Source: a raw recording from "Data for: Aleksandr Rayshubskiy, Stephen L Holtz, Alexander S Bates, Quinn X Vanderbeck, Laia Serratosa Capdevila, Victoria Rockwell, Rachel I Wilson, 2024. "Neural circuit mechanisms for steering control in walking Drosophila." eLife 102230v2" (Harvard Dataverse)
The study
It concerns neural control of steering in walking Drosophila. This part of the deposit holds 177 volumetric two-photon trials of the central complex, from four experimental and four control flies. Labels suggest the pump puffs (presumably ATP) were meant to activate P-EN1 neurons through the ATP-gated channel P2X2 while E-PG compass neurons were imaged.

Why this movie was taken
It is one control trial (fly 02, trial 4), inferred to carry P2X2 without a P-EN1 driver, in a living fly presumably tethered on a ball. Top: green is channel 1, inferred GCaMP6f in E-PG neurons (brighter when calcium rises); magenta is the red detector, source unknown. Bottom: green dF/F of the same field, black-red-yellow-white for 0 to 1.3, baseline each pixel's 20th percentile. 250 frames, 0.2421 s each, 0 to 60.5 s. Inferred puffs at 4.0, 18.4, 29.5, 34.6, 38.9, 43.1, 52.2, 56.6 and 60.4 s, from an unlabelled rig channel. Each frame averages 3 volumes of 16 planes, so depths overlap; smoothed, no motion correction, so brain movement can change dF/F. The neuropil is not named; scale and orientation are unknown, and walking is not shown. The trial was not chosen for its content and may be uneventful.

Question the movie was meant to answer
Does the green signal change in place or strength over the trial, and is any change related in time to the puffs?

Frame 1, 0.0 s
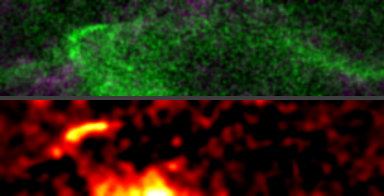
E-PG neurons are the compass cells of the fly's central complex. In other work, each samples a wedge of the ellipsoid body and sends an axon to the protocerebral bridge. Recurrent excitation and broad inhibition confine their activity to a local bump that tracks heading. P-EN1 neurons carry bridge activity back to the ellipsoid body with an angular offset, so when the fly turns, the more active side pushes the bump around.

The experiment drives that shift artificially, with ATP opening P2X2 cation channels in P-EN1 cells. This fly presumably lacks the P-EN1 driver, so the puffs should not depolarise those cells directly. Any response time-locked to them would suggest leaky expression, a pressure effect, brain movement or fly behaviour.

Before the first puff, E-PG calcium is already unevenly distributed. GCaMP is well above its trial baseline in a thin curved strip of neuropil and in a broader patch cut off by the field edge, while the neurites on the opposite flank fluoresce but stay near baseline. This spontaneous pattern probably reflects a localised compass bump, perhaps seen in two parts of the E-PG arbor. With depths overlapped and the neuropil unnamed, I cannot assign a heading, and tissue displacement could also brighten so thin a strip.

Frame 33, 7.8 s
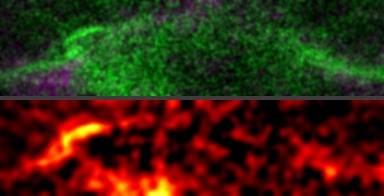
E-PG activity collapses and then returns in the same two places, and the collapse comes before the first puff. At 1.2 s the broad patch of arbor had spread toward the curved strip. By 2.7 s the patch was near baseline and the strip much weaker, so the 4.0 s puff cannot have caused the drop. Both stayed low after the puff and recovered only between 6.6 and 7.8 s, almost four seconds after it. That lag argues against fast P2X2-driven excitation, as expected of a control.

Strip and patch falling and rising together suggests they share a bump, or at least a common input. No equally strong peak appears on the opposite flank, which brightens only modestly. The bump therefore probably shrank, as it can when flies stop walking in other work, or moved to wedges outside this field. Brain movement also remains possible: while the signal was low, the strip blurred and thin lines above baseline ran along both flanks.

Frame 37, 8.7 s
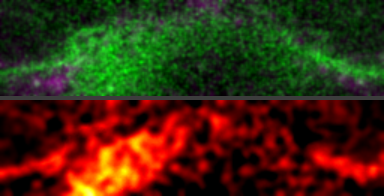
E-PG activity now moves off the field edge and up the arch of neuropil toward the midline, and the curved strip fades as it goes. At 7.8 s calcium is highest along the field edge and the strip is bright. By 8.5 s the body of the patch is strongest, with raw GCaMP brightening there. By 8.7 s the activity slants inward while the strip has fallen to about half and the part of the field edge nearer the midline to about a quarter of its level at 7.8 s.

This fits a bump that is rotating, with excitation recruiting neighbouring E-PG cells as inhibition silences those left behind. GCaMP6f is fast enough to report that. The strip probably carries calcium in E-PG neurites whose wedges lie at or beyond the cut edge of the field, so strip and patch can belong to one bump without changing together. The brain lies almost still over this second, so sideways movement explains little, though a change in depth cannot be excluded.

No puff falls in this interval: the last was more than four seconds ago, so the change is probably spontaneous.

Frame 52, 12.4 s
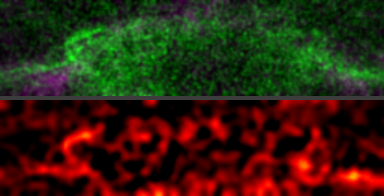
E-PG activity twice climbs the arch and twice falls back to the field edge. At 9.0 s it spans from the patch across the midline and reaches weakly into the opposite arbor, raising midline calcium about fourfold for half a second. The patch is intense at 9.2 s, then fades until by 10.2 s only a spot at the field edge remains. It surges again at 10.7 to 11.2 s, the strongest so far, with just a slight rise near the midline. By 11.9 s activity is back along the field edge, and by 12.4 s the patch is near baseline. Raw GCaMP brightens in the same places.

A bump swinging toward the midline and back would produce this, with recurrent excitation sustaining the active E-PG cells and inhibition holding most of the opposite arbor down. The first swing carried it farthest.

The final loss could mean the bump weakened or slid out past the field edge. The strip is dim during the surges and sharpens again at 11.6 to 11.9 s as activity returns to that edge, which favours sliding. No puff occurred after 4.0 s, so both surges are probably spontaneous.

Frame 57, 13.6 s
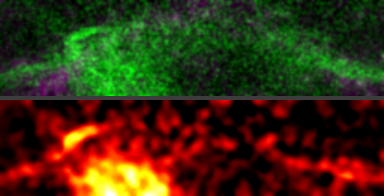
E-PG activity leaves the familiar patch of arbor, then returns there within about half a second. At 12.6 and 12.9 s the patch is at or below baseline in both dF/F and raw GCaMP, while arbor nearer the midline brightens modestly along the field edge. By 13.1 s that rise has faded. The patch is clearly active again at 13.4 s and intense at 13.6 s. This gives modest support to the idea that the bump shifted to neighbouring E-PG cells, probably partly outside the field, and swung back, as it could during a turn and return. A bump that weakened and re-formed is also possible.

The activity reappears first along the field edge, and the strip follows at 13.6 s, about a quarter of a second after the patch. That order fits neurites serving the edge wedges, although flank outlines shift slightly in between and depth may contribute. The patch's stronger, broader rise is harder to explain by motion. The last puff was over nine seconds earlier, so this recovery is probably spontaneous.

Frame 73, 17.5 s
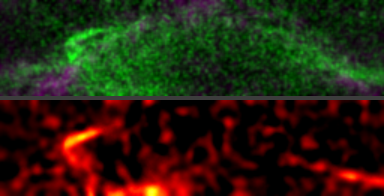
E-PG neurons hold intense activity for about two seconds, then release it before the second puff. From 13.6 to 15.6 s the patch of arbor strengthens and spreads from the field edge toward the curved strip, with raw GCaMP brightening too, yet its border toward the midline stays steep and the arbor beyond remains low. The 10.9 s surge was about as strong but far shorter. This fits a bump kept up by recurrent excitation and confined by inhibition, probably while heading changed little, though walking is not shown. Fine neurites leaving both flanks brighten as well, as expected if active E-PG cells carry calcium along their processes.

Most of the loss comes between 15.6 and 16.3 s. By 17.5 s only a remnant along the field edge stays clearly above baseline, and no matching rise appears on the opposite flank. The strip outlasts the patch together with that edge remnant, so the bump probably slid toward wedges at or beyond the field edge as well as weakening.

The decline is already under way before the 18.4 s puff, so continued low activity afterwards could not be credited to ATP.

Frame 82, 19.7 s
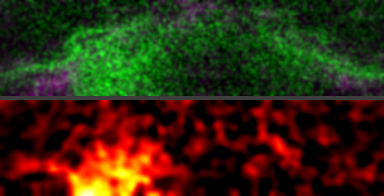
E-PG neurons rebuild their activity in the familiar patch of arbor around the second puff, but the rise seems to start just before it. The remnant along the field edge is still small at 18.0 s. It widens along that edge by 18.2 s, and calcium then climbs inward, with the patch strong by 19.0 s, slightly weaker at 19.4 s and intense again at 19.7 s. Raw GCaMP brightens there too, while arbor across the midline stays low.

Growth from the edge inward suggests the bump slid back into view or regained strength, as it did without any puff before 13.6 s. The puff could still have boosted it, through fly behaviour or leaky P2X2 expression; averaging and smoothing leave a lead of about 0.2 s uncertain. The 4.0 s puff had no such prompt rise, so coincidence is more likely.

The strip fades after 19.0 s as activity moves inward and the edge nearer the midline weakens. That is what neurites of the edge wedges would do as the bump moves away from them, with brain movement at most a minor contributor.

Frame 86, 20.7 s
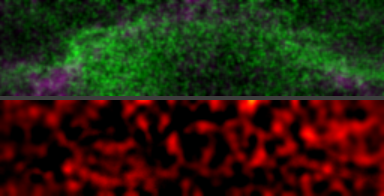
E-PG neurons lose the activity they had just rebuilt, in under a second. The patch is intense at 19.7 s, about half as strong at 19.9 s, reduced mainly to a spot at the field edge by 20.2 s, and near baseline by 20.7 s. Raw GCaMP dims there but stays visible, as expected of resting indicator in E-PG arbors that have become quieter. The last activity sits at the field edge, as in earlier losses, so the bump either weakened or slid out of view. The opposite flank rises only faintly and diffusely at 20.7 s, too little to show a transfer.

At 19.9 s the strip flashes as a thin line tracing the neuropil border, then breaks up while the patch falls. That brief outline probably reflects brain movement, which may exaggerate the first drop but hardly explains the sustained loss.

The collapse begins over a second after the 18.4 s puff and resembles earlier losses without one, so nothing here requires an ATP effect.

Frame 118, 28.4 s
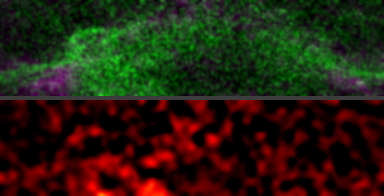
E-PG neurons complete another rise and fall in the familiar patch of arbor with no puff to drive it. Calcium flickers modestly there from 21.9 to 23.3 s, is strong from 23.8 to 24.8 s and is largely gone by 25.3 s. At 27.2 s much of the patch is below baseline and its raw GCaMP is dimmer, so these E-PG cells are probably near their quietest, perhaps inhibited by a bump elsewhere. No strong peak replaces it across the midline, so the bump either lies outside the field or has weakened.

At 23.3 s the strip is sharp and bright while the patch is weak, with similar lines along both flanks. This matched outline favours brain movement over local calcium, and it disappears when the tissue settles back at 23.6 s. The strip can therefore mislead at moments of displacement, even if it mostly follows activity at the field edge.

At 28.4 s the field edge brightens faintly, no more than the flickers before 23.3 s. That is too little to show that the bump has begun to return.

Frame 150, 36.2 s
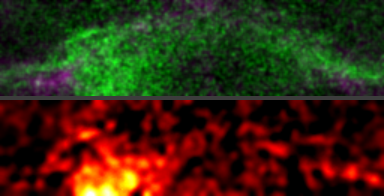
E-PG neurons fire up the same patch of arbor three times, twice around puffs, and briefly favour the opposite arbor in between. The patch jumps at 29.4 s and peaks at 29.6 s. Most of that rise fits before the 29.5 s puff, so ATP is unlikely to have started it. By 30.4 s the patch is low, and a weaker remnant along the field edge, with the strip, lasts until about 31.6 s.

At 32.1 s the opposite arbor then rises broadly, to more than three times its usual level, as patch and strip fall to baseline; it fades by 33.0 s. Such an exchange, with the brain nearly still, gives moderate support to the bump crossing briefly to other wedges, more than two seconds after the puff. The rise is much weaker than the patch at its peak, so a weak or partly hidden bump is likely.

The patch begins to return by 33.9 s and is strong at 34.4 and 34.6 s, so this rise too starts before its puff at 34.6 s. It drops by 35.1 to 35.4 s and becomes intense again at 36.2 s, with raw GCaMP brighter too. The last rise could be a behavioural response, but similar spontaneous rises keep coincidence plausible.

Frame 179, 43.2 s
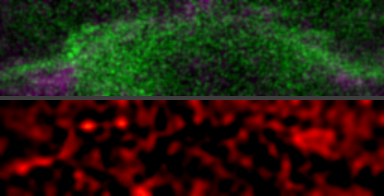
E-PG neurons produce one of their strongest surges in this trial, at 37.6 to 37.9 s, three seconds after the last puff. From 36.6 to 37.4 s activity sits along the field edge with the strip bright. The patch then nearly triples in half a second, and strip and fine neurites on both flanks brighten with it, as when one active group of E-PG cells lights its arbor and its processes together. By 38.4 s the patch is down to about a quarter of its peak, so this collapse comes before the 38.9 s puff.

A smaller rise at the edge is already under way at 38.6 to 38.8 s and is lost between 39.2 and 39.7 s. That second loss does follow the puff, though it resembles losses without one. Activity rebuilds from 40.3 s, peaks near 41.8 s farther up the arch, and is near baseline by 43.0 s, just before the 43.1 s puff. The rebound starts over a second after the 38.9 s puff, so an indirect effect is possible, but earlier puffs show no consistent delay.

The strip is bright while activity lies at the edge and dim while it lies farther up the arch, which fits one moving bump. The opposite arbor stays low throughout.

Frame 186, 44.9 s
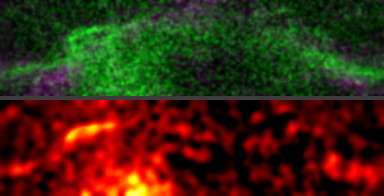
E-PG neurons stay quiet for about a second after the 43.1 s puff, then reactivate the familiar patch of arbor rapidly. The patch is lowest at 43.7 s, begins to rise at 44.2 s and becomes strong between 44.5 and 44.7 s, with raw GCaMP brightening too. By 44.9 s the strongest activity is narrower, nearer the midline and against the field edge, so the bump may be shifting among neighbouring E-PG cells.

A rise starting about a second late is slow for P2X2-driven excitation: in two trials from flies with the P-EN1 driver, E-PG activity usually begins to rise within about 0.4 s of a puff. The rebound after the 38.9 s puff had a roughly similar delay, so a behavioural response remains possible, but earlier puffs did not share it and spontaneous rises look alike.

While the patch is silent, thin lines trace the strip and both flanks as the brain shifts slightly, so they probably reflect movement. The brain has settled by 44.9 s, when the strip brightens along with the field edge, which fits calcium in neurites of the edge wedges.

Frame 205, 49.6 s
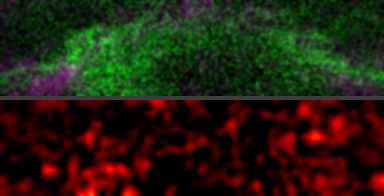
E-PG neurons keep a narrow bump going along the field edge for about three seconds, with one strong surge, then let it fade with no puff nearby. At 45.7 s activity is compact, slightly nearer the midline than at 44.9 s, while the inner patch has gone quiet. It eases by 47.1 s, then surges at 47.5 to 48.0 s across edge and patch, reaching back toward the strip's flank, with raw GCaMP brightening too. By 48.3 s the surge has mostly gone, and by 49.6 s only small remnants remain. This supports the bump shifting among neighbouring E-PG cells and partly back, as small turns could cause, although brain movement could mimic the smallest displacements.

The strip stays bright for as long as activity holds the field edge, from 45.7 to 48.3 s. It disappears by 49.0 s, when the remaining calcium is modest and lies farther up the arch. This again suggests that the strip carries calcium in E-PG neurites belonging to wedges at or beyond the edge, although its raw outline also blurs and depth may add to the loss.

The last puff was at 43.1 s, so the surge and final loss are probably spontaneous.

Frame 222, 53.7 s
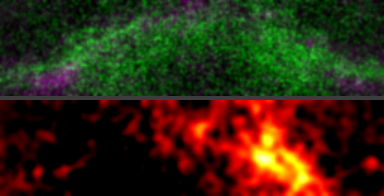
E-PG activity now clearly crosses the midline, the strongest evidence so far in this trial for a moving compass bump. After near silence through 52.0 s, the familiar patch of arbor flashes on at 52.2 s and has shrunk to the field edge a quarter of a second later. At 52.7 s neither side is strongly active. By 53.0 s the patch is at or below baseline, while modest activity spans from the midline into the opposite arbor. By 53.3 s that opposite group is strong, and by 53.7 s intense, with raw GCaMP brighter there and the old patch dark. Such an exchange fits a ring network in which newly excited E-PG cells rise while inhibition quiets the former ones, as during a turn. Brain movement alone poorly explains so broad a reversal.

The patch rises in the same quarter second as the 52.2 s puff, so which came first is unresolved. It is already fading in the next quarter second, and the crossing starts about 0.8 s after the puff. A puff-evoked turn or leaky P2X2 is possible; no earlier puff was followed by so strong a crossing, so a spontaneous turn remains plausible.

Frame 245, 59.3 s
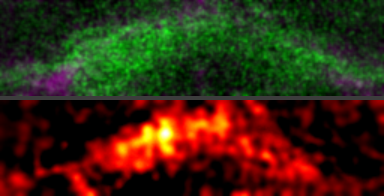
The E-PG bump crosses back over the midline, this time through the arbor in between. The opposite group weakens by 54.7 s, then recovers as activity also spreads toward the midline from 54.9 s, and is most intense at 56.1 s, so a bump there can re-strengthen without a new puff. By 56.6 s it has collapsed, leaving modest calcium that shifts toward the midline by 57.3 s. A band spans the midline and is strongest there at 58.3 to 58.6 s, and by 59.3 s the strongest activity lies on the side the bump had left, where raw GCaMP also brightens. Intermediate E-PG cells rising in turn fits a bump moving around the ring, as during a turn. Modest calcium persists on the opposite flank, however, so a widened or re-formed bump is possible. Brain movement poorly explains so ordered a transfer.

In the quarter second containing the 56.6 s puff, the opposite group is already down to about 40 per cent of its level just before. GCaMP6f could hardly decay that far in the short time left after the puff, so the collapse probably began first. The slower travel across the midline does follow the puff, so a puff-evoked turn or leaky P2X2 remains possible, but one such return cannot rule out spontaneous turning.

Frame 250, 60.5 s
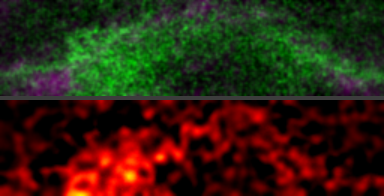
E-PG activity keeps moving away from the midline and narrows as it goes, which favours a bump completing its return over one that has simply widened. At 59.5 s calcium still spans the midline, but by 59.8 s the opposite flank has mostly faded. By 60.0 s the returned side is strong and better bounded. It is weaker by 60.3 s, and by 60.5 s the brightest activity lies farther from the midline, against the field edge, where raw GCaMP is also bright. Inhibition probably silences the trailing E-PG cells as the leading ones are recruited, though small brain shifts may add to the last step.

The weakening is visible before the 60.4 s puff, and the movie ends too soon to test that puff. Across the trial, E-PG activity changed clearly in both strength and place, but with no consistent delay or direction after puffs. That fits a control with mostly spontaneous dynamics, although nine puffs without walking data cannot exclude a weak or behavioural effect.

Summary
E-PG neurons form the fly's compass. In other work, recurrent excitation and broad inhibition confine their activity to a bump, and P-EN1 neurons shift it during turns (PMC5440168). Here, E-PG calcium repeatedly rose and fell in one patch of arbor beside the midline. It collapsed by 2.7 s, recovered by 7.8 s, climbed across the midline at 9.0 s, surged at 10.9 s, and was sustained at 13.6–15.6 s. Further episodes peaked near 19.7, 24.1, 29.6, 34.6, 36.2, 37.9, 41.8, 44.7 and 47.9 s; the one at 37.9 s was among the strongest. Most losses left little activity across the midline, so the bump either weakened or slid past the field edge; at 32.1 s the opposite arbor rose briefly. From 52.2 to 53.7 s activity crossed clearly to the opposite arbor as the patch went dark. It returned through the midline between 56.6 and 60.0 s, and narrowed by 60.5 s. These exchanges fit a moving bump, probably driven by turns, though walking is not shown. The curved strip mostly followed activity at the field edge, with brief brain shifts adding to it.

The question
Partly answered. E-PG calcium clearly changes in strength (0.0, 2.7, 13.6, 17.5, 37.9 s) and in place (9.0, 32.1, 53.7, 58.3, 60.0 s). No consistent relation to the puffs appears, and on average activity changed no more around puffs than at arbitrary times. The first collapse preceded the 4.0 s puff, rises around 18.4, 29.5 and 34.6 s probably began before the puff, and falls began before those at 43.1 and 56.6 s. Surges at 9.2–15.6, 24.1, 37.9 and 47.9 s had no puff nearby. In two trials from flies with the P-EN1 driver, E-PG activity usually rose in one fixed place within about 0.4 s of a puff; nothing so regular occurs here. Rebounds after 38.9 and 43.1 s and the crossings after 52.2 and 56.6 s are compatible with an indirect effect, and the order at 52.2 s is unresolved. One control trial cannot exclude a weak effect.

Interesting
1. E-PG activity kept returning to the same patch after quiet spells of up to several seconds (7.8, 13.4, 29.4, 33.9 s). The network may retain a heading while its bump weakens, or the fly may keep returning to one heading. Confidence is moderate for the recurrence, low for its cause. Imaging the whole compass with walking and visual cues recorded would separate these.

2. E-PG activity crossed by different routes: an exchange with neither side strongly active at 52.7 s, then a midline band at 58.3 s. The bump may sometimes jump and sometimes slide, or the first may have passed outside the field. Confidence is low, because the field cuts off part of the arbor. Faster whole-structure imaging, tracking bump phase against turning velocity, would test it.

3. The strip was bright when activity lay along the field edge (0.0, 15.0, 47.0 s) and dim when it lay farther up the arch or across the midline (9.2, 41.8, 53.7 s). It probably holds neurites of E-PG cells whose wedges lie at or beyond that edge. Confidence is moderate: movement clearly contributes at 19.9 and 23.3 s, and depth changes are uncorrected. A structural marker in single E-PG cells with volumetric motion correction would test it.

